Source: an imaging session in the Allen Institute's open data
# Deep visual cortex cells that take turns, in a mouse that often misses what they report

The most active neurons in this patch of primary visual cortex fired hardest when the screen was blank. Four cells produced large bursts, mostly in the grey gaps between flashed pictures, and the next picture shut those bursts off within a tenth of a second. Around them, 37 other cells fired during the pictures and together identified them almost without error.

The mouse made uneven use of that information. Her task was to report whenever the picture changed. One picture appeared as the new one 39 times and she never licked in time for it, although the recorded cells identified it on 38 of those occasions. When she did lick in time, the cells' response to the next flash fell to about half its usual size.

## The circuit and the experiment

The cells are excitatory neurons 375 µm below the surface, a depth that probably corresponds to upper layer 5. This layer combines local visual input with feedback from other areas and sends much of the cortex's output to the rest of the brain. The neurons made the calcium indicator GCaMP6f, which brightens when they fire, and were imaged 31 times a second. In the field, about 350 by 400 µm, 86 distinct cells could be picked out; silent ones were probably missed.

The mouse, a 138-day-old female, stood head-fixed on a running disc. For an hour, natural pictures flashed for 250 ms each, separated by 500 ms of grey. One of eight pictures repeated until it was replaced, and a lick 150–750 ms after the change earned water. About 4% of flashes were omitted. She had learned the task on other pictures and had met this set in four earlier sessions. Five minutes of grey screen came before and after the task, and ten showings of a 30-second film ended the session.

She ran for 68% of the task, typically at 21 cm/s, and earned water on only 86 of 310 changes. The pictures are numbered here from the one she reacted to most (1) to the one she reacted to least (8). All measurements come from this one session.

## Narrowly tuned cells together identify each picture

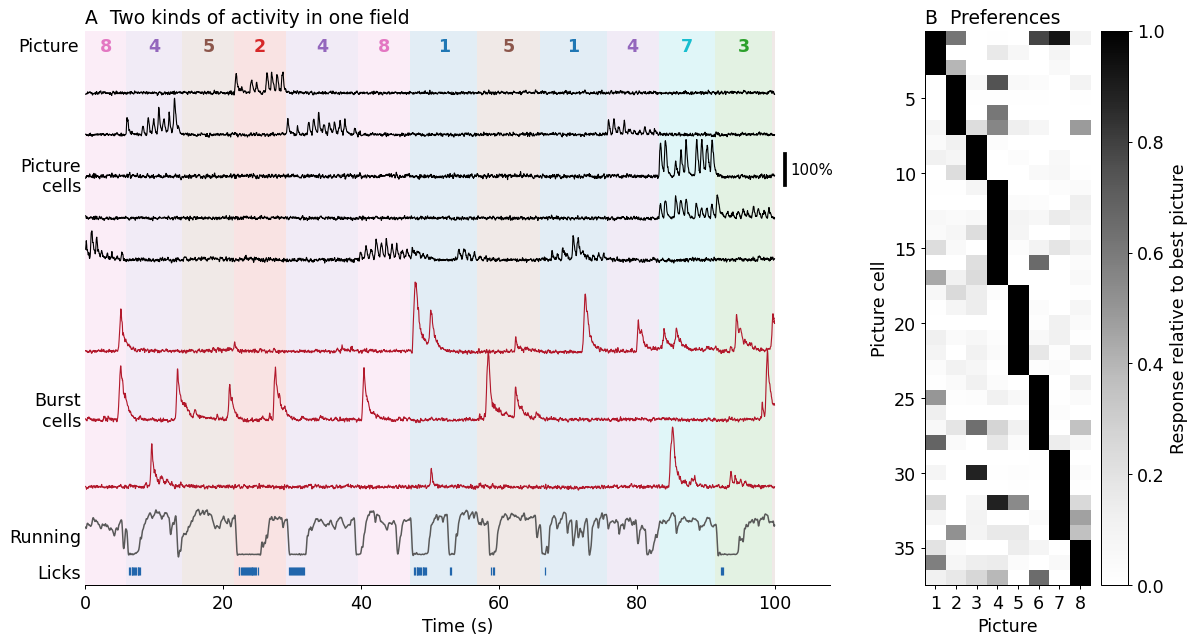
Thirty-seven of the 86 cells (43%) responded clearly to at least one picture, whereas none did when the timing and order of pictures were scrambled. These "picture cells" were narrowly tuned. For 25 of them, no second picture drew even half the best response (panel B), and 34 kept the same favourite in both halves of the hour.

Their dependability varied widely. The median cell gave a detectable response to 22% of the flashes of its favourite picture. Nine cells did so on 71–95%, following the rhythm flash after flash (examples in black in panel A; shading marks which picture was being repeated). Together the population identified the picture on 98% of single flashes held out for testing, against a chance level of 12.5%. The work was shared: pictures 1 and 8 had no dependable cell, and the nine alone did no better than the remaining picture cells (86% each).

The picture cells also kept a stable order in time. The median cell reached half its peak about 115 ms after picture onset, the earliest at 80 ms and the latest at 210 ms. These delays were reproducible between separate sets of trials (correlation 0.90). Position gave no hint of preference. Of pairs within 50 µm, 7% shared a favourite, compared with 13% of pairs more than 200 µm apart, and tuning similarity was unrelated to distance (correlation 0.01).

The likely explanation for the narrow tuning is that each cell crosses threshold only when a picture happens to place the right features in its small part of the visual field. Eight pictures are a narrow test: 25 of the other 49 cells responded repeatably to the film.

## Four burst cells favour the gaps

Four cells behaved very differently (three appear in red above). Each produced 148 to 290 large calcium surges during the task, on average one every 12 to 24 seconds. A typical surge raised fluorescence by 110–220% over about 300 ms, compared with about 20% for a single detectable response in the median picture cell. Surges this large very probably reflect bursts of spikes. These four "burst cells" accounted for about 40% of the summed activity signal of all 86 cells, though fluorescence exaggerates bursts and their share of spikes may be smaller.

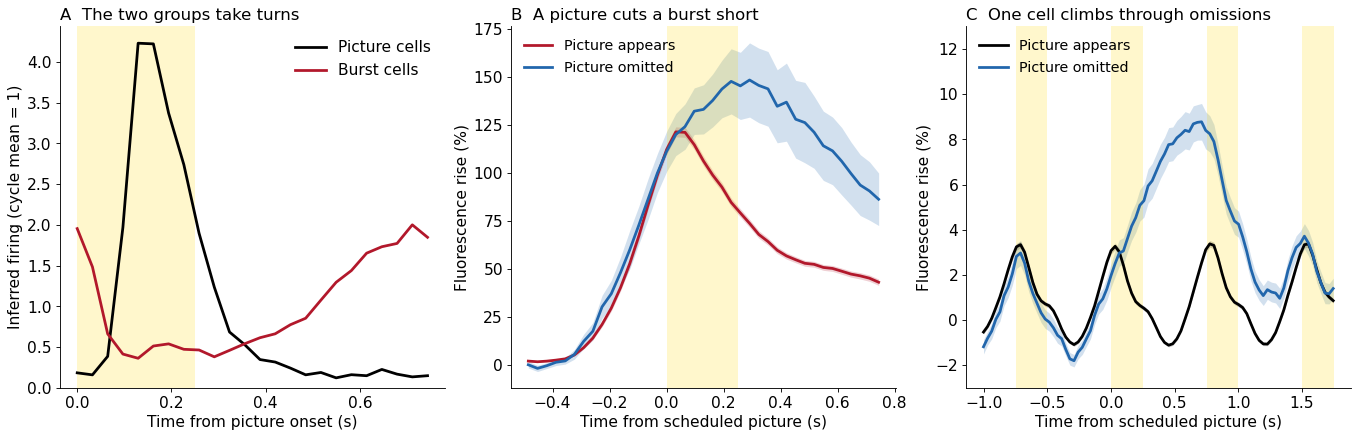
The bursts look haphazard in a raw trace, but they kept to the rhythm of the screen. Of 880 bursts, 65% began 100–350 ms after a picture vanished, a window covering a third of the cycle. The share ranged from 48% to 86% across the four cells and was nearly the same during steady running, so stops and starts did not create it. Picture cells and burst cells therefore tended to take turns (panel A; yellow marks the picture's time slot). Burst-cell firing climbed about fivefold on average from its low during the picture to the end of the gap. The climb was only about twofold in the two most active cells, which also fired during particular pictures.

Bursting did not require pictures. Three of the cells burst on the plain grey screen before the task, at half their task rate or more, and dropped to a third of that task rate or less when the mouse rested. The fourth did the reverse, bursting once in the first five minutes and most often during rest.

The burst cells were still visual. Each burst more often with some pictures than others, and three responded repeatably to the film. Three of them, 230–370 µm apart, burst in the same cycle about three times as often as their picture preferences would predict, which suggests a shared input or a shared dependence on the animal's state.

Layer 5 pyramidal cells in mouse visual cortex can switch to high-frequency firing when input to their upper dendrites coincides with input near the cell body (Shai and colleagues, 2015). That these four are such cells is a guess. They were of ordinary size, 13–16 µm across, one signal may partly come from a bright dendrite, and their projections are unknown.

## A picture cuts a burst short

Omitted flashes show what ends the bursts. On 520 occasions a burst was under way just as a repeated picture appeared. In each of the four cells, average fluorescence had turned downward by 65–100 ms, and only 2% of these bursts gained further height between about 80 and 230 ms. On 26 occasions a burst was under way and the scheduled picture failed to appear. Then 62% kept growing, though only one of five did in one cell, and the average peak came about a quarter of a second later (panel B).

The picture itself therefore ends the burst, since an internal clock tracking the rhythm would have ended it on omissions too. The cut-off comes about as early as the first picture cells respond. The probable mechanism is fast inhibition, recruited broadly by any picture, which silences cells that the picture does not strongly excite. Inhibitory cells were not recorded, so a sudden loss of excitation remains possible.

A fifth cell showed a graded version of the same behaviour. Its activity climbed in the gaps and fell when a picture came. When the picture was omitted, it simply went on climbing, averaging 8% above baseline late in the cycle instead of nearly zero (panel C). It was the only cell with a strong omission response in both halves of the session. Three weaker candidates and one burst cell showed hints.

With familiar pictures, similar ramps are common in VIP inhibitory neurons of the upper layers in this task, and rare in excitatory cells there (Garrett and colleagues, 2020). This cell need not be signalling a broken expectation. Its rise began before the picture was due, and it was also active on the grey screen before the task. Release from suppression would be enough to explain it.

## Repetition trims the response by about a third

While the mouse ran, the picture cells' response to a new picture was 1.44 times their response to the same picture after several repeats. It fell to 1.25 on the second flash and 1.12 on the third, then settled by about the sixth. Thirty-three of the 37 cells responded more to the first flash. One omitted flash restored part of the loss, lifting the next response to 1.19.

The mouse sometimes treated that next flash as new. She halted for 27% of the repeated pictures that followed an omission, compared with 9% of ordinary repeats and only 3% of the omissions themselves. Hu and colleagues (2021) found the same pattern in licking and reproduced it with a model in which synapses weaken with use and recover with rest. Such adaptation is the probable source of the change signal here, although this recording cannot say at which synapses it occurs. Whether it caused her mistakes is less clear, because these cells responded no more strongly after omissions when she halted than when she ran on.

## The cells identify the changes that the mouse ignores

Her running revealed more than her licking did. Of 246 changes that came while she was running, she halted for 152 (62%), losing half her speed by about 290 ms. A successful lick typically came at 600 ms. Of those halts, 85 ended in a rewarded lick, 21 in a lick that came just too late, and 46 in no lick. Many apparent misses were thus changes she had reacted to.

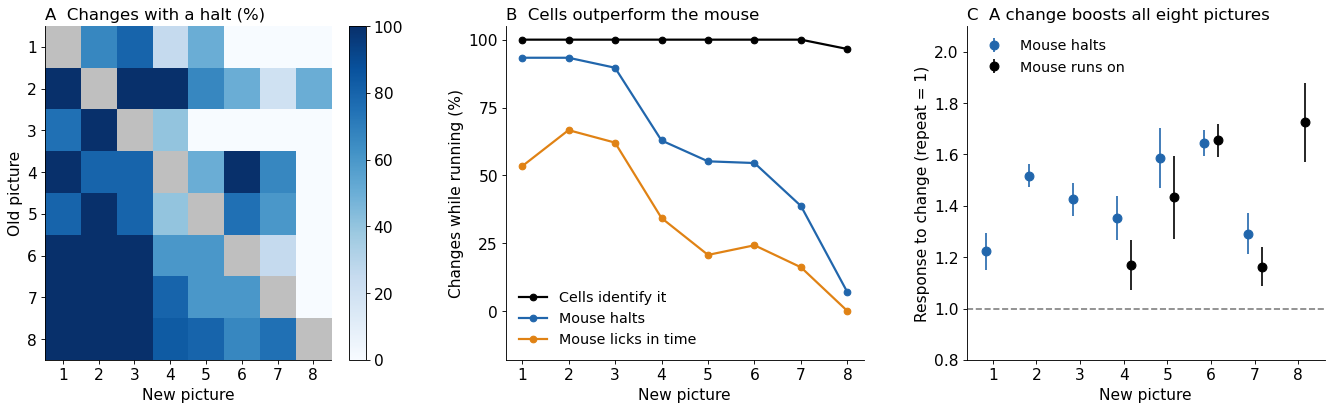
Whether she halted depended on the direction of the change (panel A). She halted for 90–93% of changes to pictures 1, 2 and 3, but for only 2 of 29 changes to picture 8. Yet she halted for 30 of 35 changes away from picture 8, so she could tell it from the others. She acted as though the pictures stood on a ladder and upward steps counted most. The difference in rank predicted halts on held-out trials with a score of 0.82, where 0.5 is chance and 1 is perfect. Knowing the pair of pictures without their order gave 0.49. Most of the effect lay in the arriving picture, which alone gave 0.78, and she halted twice as often even for mere repeats of pictures 1 to 3 as for repeats of the others.

The picture cells showed little of this bias. They identified the new picture on 93 of the 94 changes she ran through (panel B). Their response was boosted 1.48-fold when she halted and 1.39-fold when she did not. Picture 8 was boosted as much as any, about 1.7-fold (panel C). For a given picture, a larger response predicted a halt only weakly (score 0.58), and the first 200 ms of the response did not do so reliably.

Lopsided detection is known in this task, and the adaptation model partly reproduces it (Hu and colleagues, 2021). On that account, pictures that drive the cortex hard should be the easy ones. In its favour, picture 8 drove these cells most weakly in absolute terms, and their first 200 ms identified it on only 23 of 29 changes. Against it, overall response size did not follow her ranking across the eight pictures (rank correlation 0.22), and picture 1, her best, was the second weakest.

The identity of the picture was evidently available in deep visual cortex when she failed. A plausible guess is that her decision relied on a coarser quantity, such as total activity over a much larger area or in another part of the visual field.

## The visual response dips sharply during licking

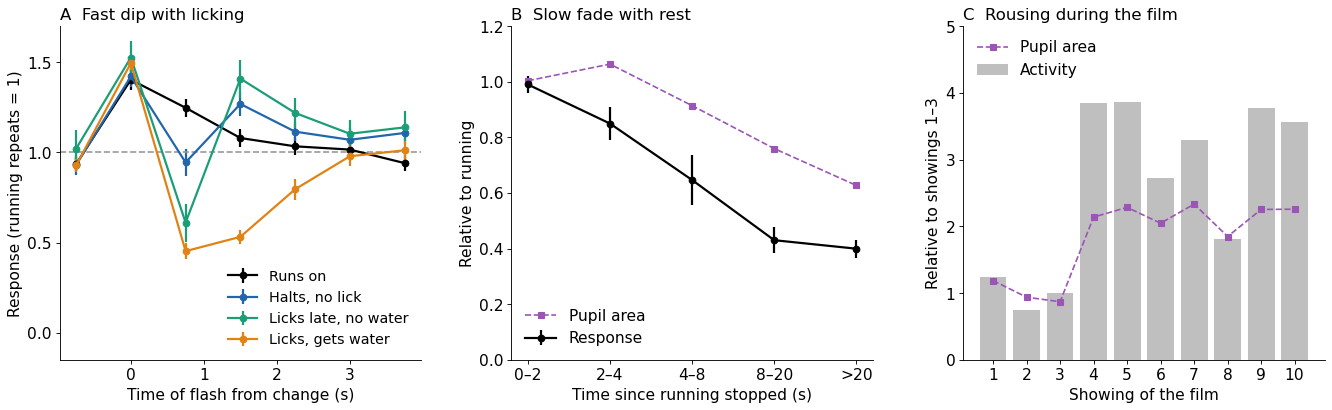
The flash after a change met a very different circuit depending on what the mouse had just done (panel A). Taking a well-repeated picture during running as 1, the response was 1.25 if she ran on and 0.94 if she halted without licking. It was 0.61 if she licked too late for water and 0.45 if she licked and was rewarded. The responses to the change itself had been similar in all four cases, so differences in adaptation are an unlikely cause. During licking, 34 of the 37 picture cells responded less than during running.

Water was not required. Among unrewarded halts of the same duration and near-zero speed, including halts at repeated pictures, the response was 0.89 without licking and 0.56 with it. That is a 37% reduction (95% interval 25–49%). The eye stayed open, and pupil size and gaze explained only a small part. The brain also shifted by about 1 µm with licking, and allowing for this removed about half the difference. Loss of focus is an unlikely cause, because the diffuse signal from surrounding axons and dendrites, which hardly depends on focus, dipped just as much. The shift more probably marks a change of posture or effort that accompanies licking.

The dip was not a fixed cost of moving the tongue. In rewarded bouts where she kept licking six or seven times a second, the response recovered from 0.37 to 0.68 within 1.5 seconds. The suppression was strongest in the first second or so of the action.

Electrical recordings in the same task have found mostly suppressed firing around reward in primary visual cortex, but could not cleanly separate reward from licking ("Reward coding across mouse visual cortical areas", 2026). This mouse's many fruitless licks point towards the action as a whole, including the face and body movements that go with it. One guess is that a signal accompanying its start recruits inhibition in the cortex or reduces input from the thalamus.

## Rest lowers the response slowly

Stopping had only a modest immediate effect when no licking was involved. The picture cells' response averaged 0.99 over the first two seconds of stillness (panel B), but many of those pictures were still fresh; for equally repeated pictures it was 10–15% below the running level. It then fell to 0.85 at two to four seconds and 0.65 at four to eight. Beyond that it levelled off near 0.4, and 36 of the 37 cells were weakened. The pupil shrank too, slightly later, and among stationary moments its size tracked the response (rank correlation 0.56). Among running moments, greater speed added nothing.

There were only seven long rests, and most of that time came in the last five minutes of the task, which raises the possibility of fading fluorescence or tired cells. However, two earlier rests gave responses of 0.53 and 0.58. Responses during running actually grew by about 30% over the hour, perhaps through a widening pupil or a drift in focus.

The film supplied a further test (panel C). The mouse sat still with a small pupil for three showings, then roused herself and began running during the fourth. In the last six showings her pupil area was doubled, and the 54 film-responsive cells were 3.2 times as active as in the first three. All but one increased. Their similarity from one showing to the next rose from a correlation of 0.21 to 0.55. Activity was 3.7 times the quiet level while she ran, and still 2.1 times during her pauses.

This is the behaviour expected of a chemical arousal signal that outlasts movement. Activity in the cortex's acetylcholine and noradrenaline inputs is known to track pupil size (reviewed by Larsen and Waters, 2018). Neither was measured here, and a wider pupil also admits more light, so part of the effect could arise before the cortex.

## What the session suggests

The picture cells kept most of their message while its strength varied more than threefold with repetition, licking and rest. Discounting fluorescence left over from the previous flash, they still identified about 90% of pictures just after a rewarded lick and 80% during long rests. Strength was far more ambiguous: a new picture during rest evoked a response of only 0.62, well below that to a much-repeated picture during running. Any downstream circuit that detects change from the size of these responses would need to allow for the animal's state. It would also need to attend to timing, because the largest signals from this patch came from a handful of cells that fired hardest between the pictures.

